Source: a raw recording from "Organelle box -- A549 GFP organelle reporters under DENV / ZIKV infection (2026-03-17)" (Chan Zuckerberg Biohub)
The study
Live human lung adenocarcinoma A549 cells, each well carrying one GFP-tagged organelle marker, were imaged in 3D every 6 h on a spinning-disk confocal. There were two uninfected wells, one dengue and one Zika well per marker. For this marker there are 9 Zika, 9 dengue and 17 uninfected fields.

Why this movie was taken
It is one field of the Zika well (D5), part of a systematic collection and not chosen for what it shows. Left panel: GFP-tagged G3BP1, listed as a stress granule marker, as a maximum projection that may not span the whole cell depth (gamma 0.7; the brightest parts can saturate). Right panel: label-free phase, one plane, same field. Scale 0.353 µm per pixel, so each panel is about 210 µm wide. Five frames, at 0, 6, 12, 18 and 24 h after the first; filming began a few hours after virus was added, exact delay and dose not given. No channel reports which cells are infected. Cells can move, divide or detach unseen between frames. Bleaching, drift and focus are uncorrected, and fields of one well may overlap and are not independent replicates.

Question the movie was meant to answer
Do the distribution and brightness of G3BP1, and the shape and number of the cells, change over 24 h in a Zika-exposed well, and does this differ from uninfected wells?

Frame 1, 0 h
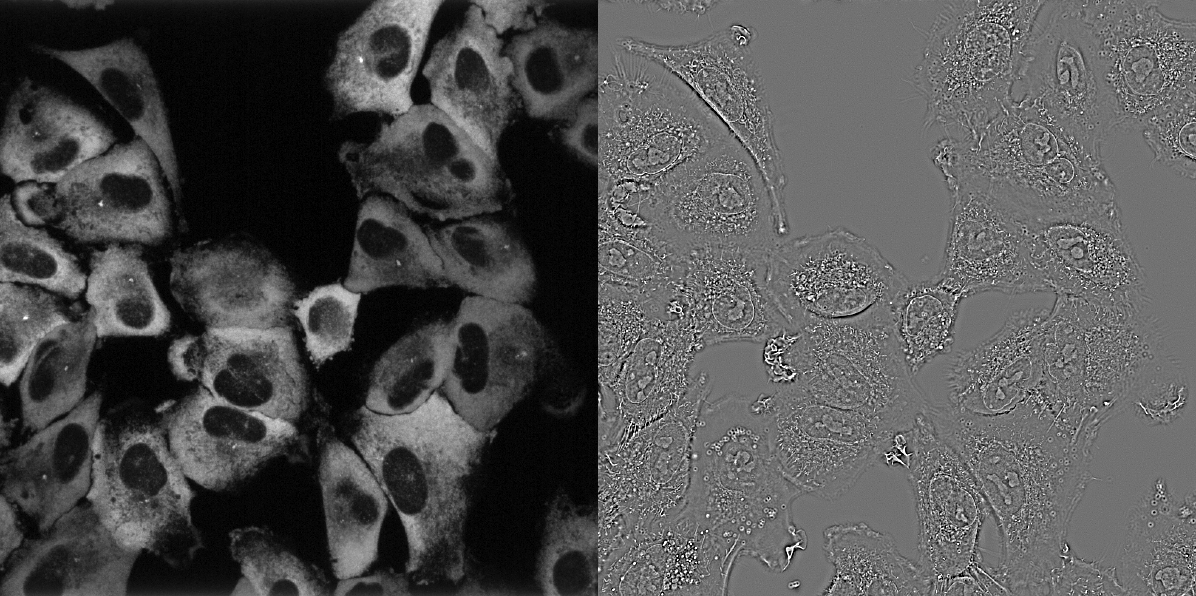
G3BP1 is spread through the cytoplasm of nearly every A549 cell, the pattern expected when translation is running and stress granules have not assembled. G3BP1 is an RNA-binding protein; when initiation stalls, for example after PKR senses double-stranded RNA and phosphorylates eIF2α, untranslated mRNA floods the cytosol and G3BP1 condenses with it into many granules per cell. In other work, Zika virus, whose RNA replicates on remodelled ER membranes, often blocks this assembly, and its capsid protein binds G3BP1. Exposure could therefore yield granules, a persistently diffuse pool, or damaged cells.

Here the nuclei stand out as dark ovals because they hold little G3BP1. Several cells carry one or two compact bright foci, often near the nucleus; these are too few to resemble a full stress response and could be small granules or aggregates of tagged protein. Cell-to-cell brightness differences probably reflect expression and cell thickness. In the central cell, signal covers the nuclear area, probably cytoplasm projected over it.

Phase shows mostly spread, attached epithelial cells with visible nucleoli and granular cytoplasm, forming sheets around open substrate. A small compact cell with a knobbly edge may be retracting or respreading after division. Nothing yet identifies infected cells.

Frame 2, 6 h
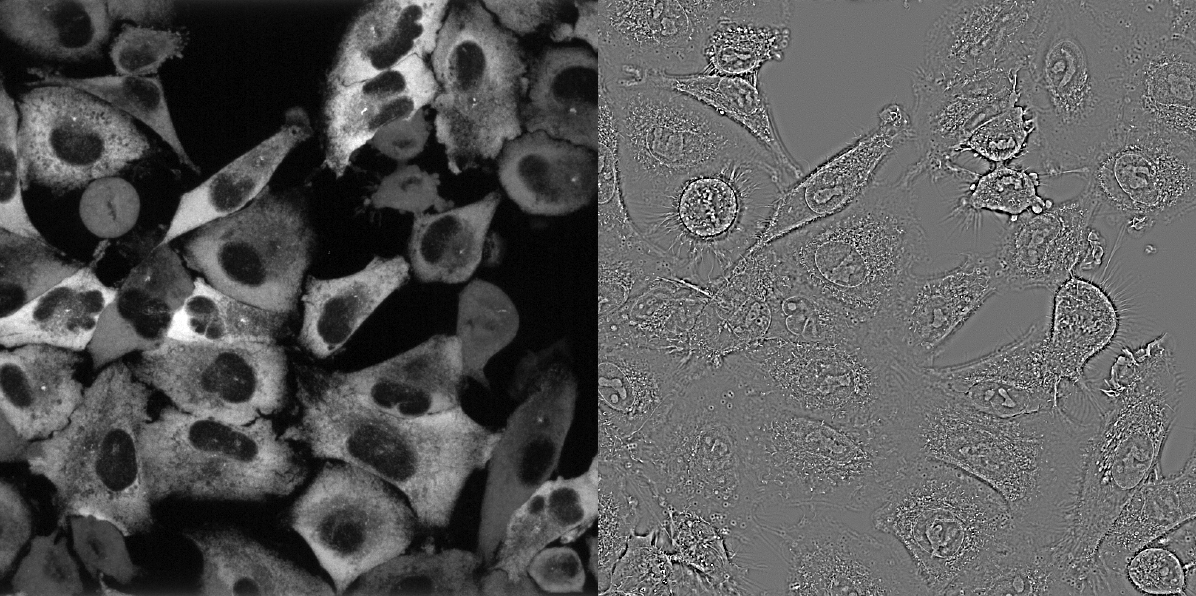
The A549 cells are still dividing and moving, and G3BP1 remains mostly diffuse, so no general stress-granule response is visible at this time point. One cell has rounded up in mitosis: G3BP1 fills it evenly except for a thin dark bar, probably the metaphase chromosome plate, while retraction fibres anchor it to the substrate. Two adjacent compact cells with similar, dim G3BP1 may be daughters respreading. Cells have shifted enough that many cannot be matched across the 6 h gap.

Several cells have deeply lobed or fragmented-looking nuclei, some curving around a cytoplasmic zone with less G3BP1 than the bright outer cytoplasm. In other work, Zika infection draws ER and, in some cell types, cytoskeleton into cages beside the nucleus (PMC10766649), which might press on it. But uninfected wells of this dataset hold similar lobed, indented and multi-part nuclei, also facing a G3BP1-poor zone, so this shape is common in the A549 line, perhaps from faulty mitosis or an ordinary centrosome and Golgi region, and does not identify infected cells. The few bright foci per cell persist without multiplying into many granules, consistent with Zika blocking assembly but equally with absent stress or infection.

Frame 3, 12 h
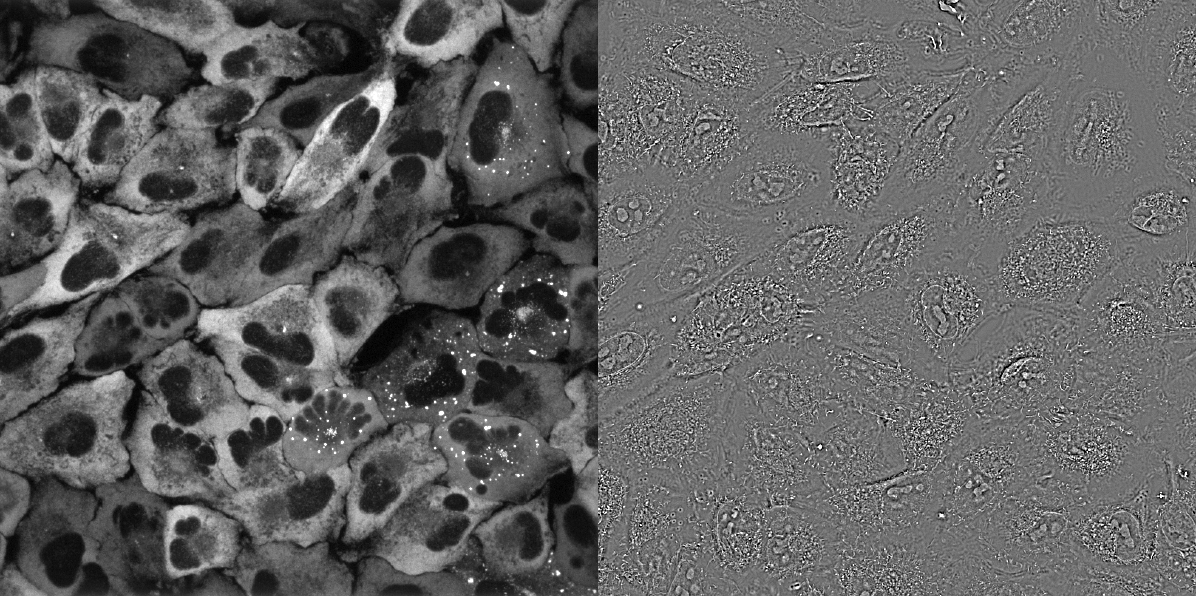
A minority of A549 cells have now assembled what look like true stress granules. In about six cells, most of them close together, G3BP1 has condensed into dozens of bright spots about 1-2 µm across, and in some the diffuse pool between them is dim, as expected if G3BP1 moved into the granules, though low expression would look similar. These cells have probably activated an eIF2α kinase. In other work on A549 cells, Zika raises phosphorylated eIF2α through PKR, after 12 h and peaking at 24 h of infection, yet infected cells kept making protein (PMC10653888), so granules need not mean a complete translation stop. Any Zika block on assembly is not absolute here. Stress unrelated to virus remains possible.

Lobed nuclei are now common, and many bend around a juxtanuclear zone with less G3BP1; in one granule-bearing cell, about eight nuclear lobes radiate like petals around it. Lobed and indented nuclei are also frequent in uninfected wells, so they are weak evidence for replication compartments, although the petal form is more extreme than those usually show. Most lobed cells keep G3BP1 diffuse, so nuclear shape and granule assembly are separable, or granules are brief.

Cells now nearly fill the field, through growth, spreading or a shifted view, with no widespread detachment.

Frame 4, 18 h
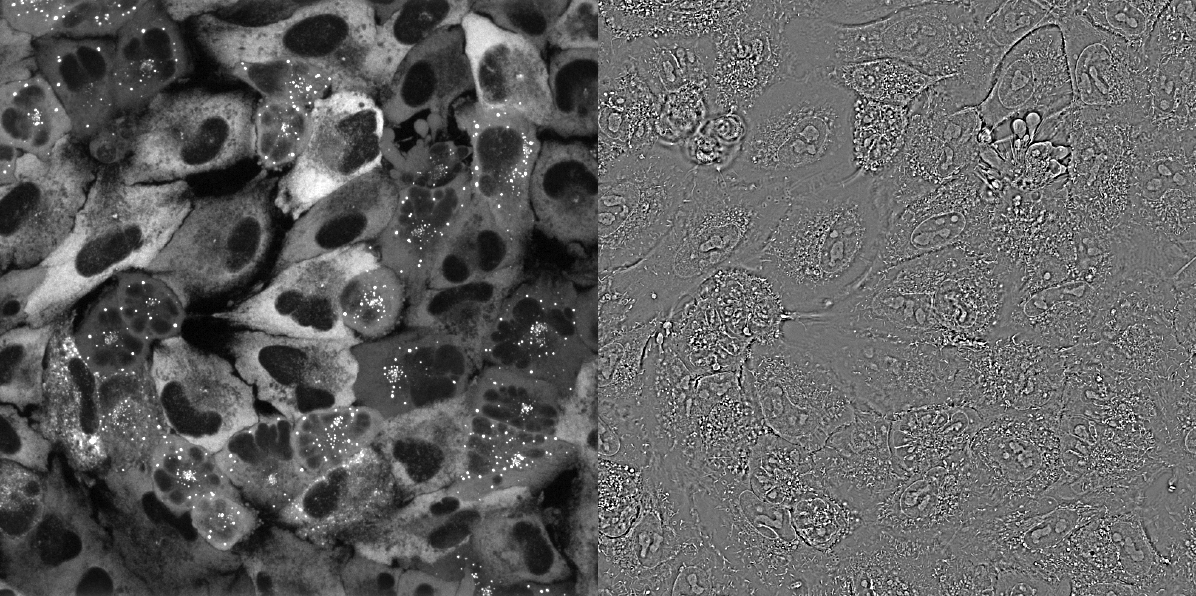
Stress granule assembly is spreading through the A549 layer: roughly 25 cells now carry many G3BP1 granules, up from about six. Several can be followed. An adjacent pair with lobed nuclei, and neighbours with comb-like or lobed nuclei, all held G3BP1 diffuse at 12 h and are granular now, while several nearby cells with smooth oval nuclei stay diffuse. In these cells a deformed nucleus comes first, which would fit replication compartments building up before viral RNA is sensed; but lobed nuclei are common in uninfected wells too, so the order may simply reflect a shape these cells already had. Some indented cells remain diffuse.

Many granules cluster in the juxtanuclear zone between nuclear lobes, with others scattered peripherally. Most of the cells granular at 12 h, including the one with the petal-like nucleus, appear granular again at or near the same place, which suggests a sustained response, though cycling between frames would be missed.

Some granular cells have rounded, and small gaps have opened. One cell is extruding large blebs filled with smooth G3BP1 while its shrunken body holds granules, so it is probably dying with granules present. Another shrunken cell is packed with fine bright granules, and two rounded bodies sit over the layer nearby. A single shrunken granular cell also appears in an uninfected well at 18 h, so granules in a dying cell are not by themselves a sign of virus.

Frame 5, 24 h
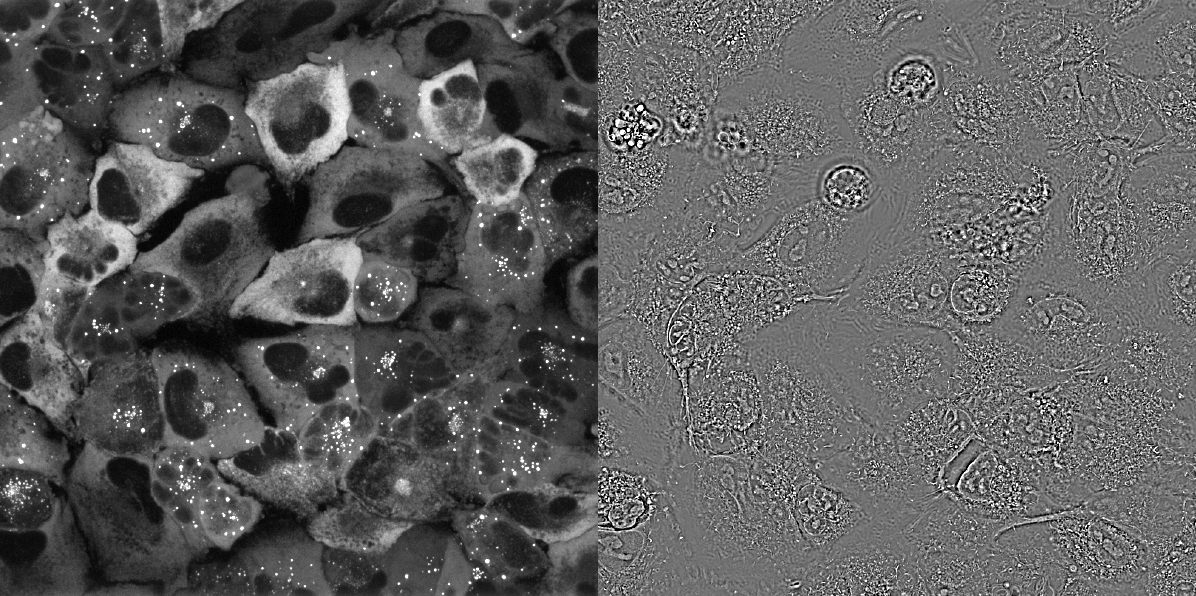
Stress granule assembly is still recruiting A549 cells, with roughly 30 now granular, but more slowly than between 12 and 18 h. Two cells with indented nuclei and diffuse G3BP1 at 18 h, one in the centre and one to its left with a crescent-shaped nucleus, now hold granules beside the nucleus. A third, with only a gently bean-shaped nucleus and diffuse G3BP1 at 18 h, is granular too, so deep nuclear lobing is not required. Their diffuse G3BP1 looks dimmer, through recruitment into granules, cell flattening or perhaps reduced synthesis.

The rounded granular cell and the adjacent pair with lobed nuclei remain granular, supporting sustained stress signalling, probably through PKR. The response may not be fixed, however: the cell with the comb-like nucleus, granular at 18 h, now shows mostly fine mottling, as if its granules had dispersed. Several bright, compact cells with indented nuclei stay diffuse, two of them since 18 h and probably since 12 h, so indentation does not commit a cell to granules. High G3BP1 alone evidently does not trigger them.

The blebbing cell is no longer recognisable, and phase shows rounded, probably dying cells or remnants over a largely attached layer. Uninfected fields at this time have almost no granular cells, so the granules go with virus exposure, although which cells are infected remains unknown.

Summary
G3BP1 reports translational stress: it is diffuse while mRNA is translated and condenses with stalled mRNA into stress granules. At 0 h it filled the cytoplasm of A549 cells with mostly oval nuclei, apart from one or two foci in some cells. By 6 h a cell was in mitosis and some nuclei were lobed. By 12 h lobed nuclei were common, many bent around a juxtanuclear zone poor in G3BP1, and about six cells held many granules. Roughly 25 cells were granular at 18 h and 30 at 24 h. Granules were still present 6 h later in most cells that could be followed, though one cell seems to have lost them. Several cells had lobed nuclei before granules, but uninfected cells often have lobed or indented nuclei too, and one cell became granular with only a bean-shaped nucleus. My reading is that viral RNA sensing, probably by PKR, triggers the granules; neither infection nor PKR activity was measured. In other work Zika-infected A549 cells phosphorylated eIF2α through PKR yet kept translating (PMC10653888), and Zika-infected Vero cells formed no granules unless stressed (PMC5531678), so a full translation stop cannot be assumed. A granular cell blebbed at 18 h, and rounded, probably dying cells appeared at 18 and 24 h, while most stayed attached.

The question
Largely answered for distribution. G3BP1 goes from diffuse (0 and 6 h) to granular in a growing share of cells (12, 18 and 24 h). Bright spots per cell-covered area rise about 3.5-fold from 0 to 24 h here and about twofold in a second Zika field, but fall in two uninfected fields, where the only cell with many granules I saw was a shrunken one at 18 h. A dengue field shows granules too, in fewer cells. Brightness shows no clear Zika effect: typical cell signal at 24 h is about 10% below 0 h here and about 20% below in the uninfected fields, with bleaching and focus uncorrected. Nuclear lobing is not specific, being frequent in uninfected cells; whether its extreme petal and comb forms are commoner with Zika was not counted. Rounding and blebbing occur at 18 and 24 h. The field fills between 0 and 12 h, but division, spreading and view shift cannot be separated, and the uninfected fields fill as well. There is one Zika well, few fields were compared, and nothing shows that the granular cells are the infected ones.

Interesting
1. Granules appear in cells whose nuclei were already lobed, but some lobed cells stay diffuse, probably for 12 h, and lobing is common without virus. Lobing may therefore be a background trait, or infection may exaggerate it before granules form. Sure that lobing is not specific, unsure whether Zika adds to it. Test: score nuclear shape blind with a nuclear marker in all wells, image every 10-20 min, then stain for dsRNA and Zika NS3.

2. Granules often gather in the cleft between nuclear lobes, where diffuse G3BP1 had been low. They may collect on microtubules or ER near replication sites, or simply where the cell is thick; uninfected cells have a similar G3BP1-poor zone, so it need not be a replication compartment. Fairly sure of the clustering, unsure of its meaning. Test: 3D imaging with dsRNA, ER and tubulin labels, plus nocodazole.

3. The brightest cells at 24 h mostly lack granules, although in other work excess G3BP1 promotes them (PMC13036192). They may be less infected or still translating, or granular cells may have stopped replacing G3BP1; their compact shape also raises brightness. Low to moderate confidence. Test: puromycin labelling, phospho-eIF2α staining and PKR knockout, with G3BP1 measured per cell volume.

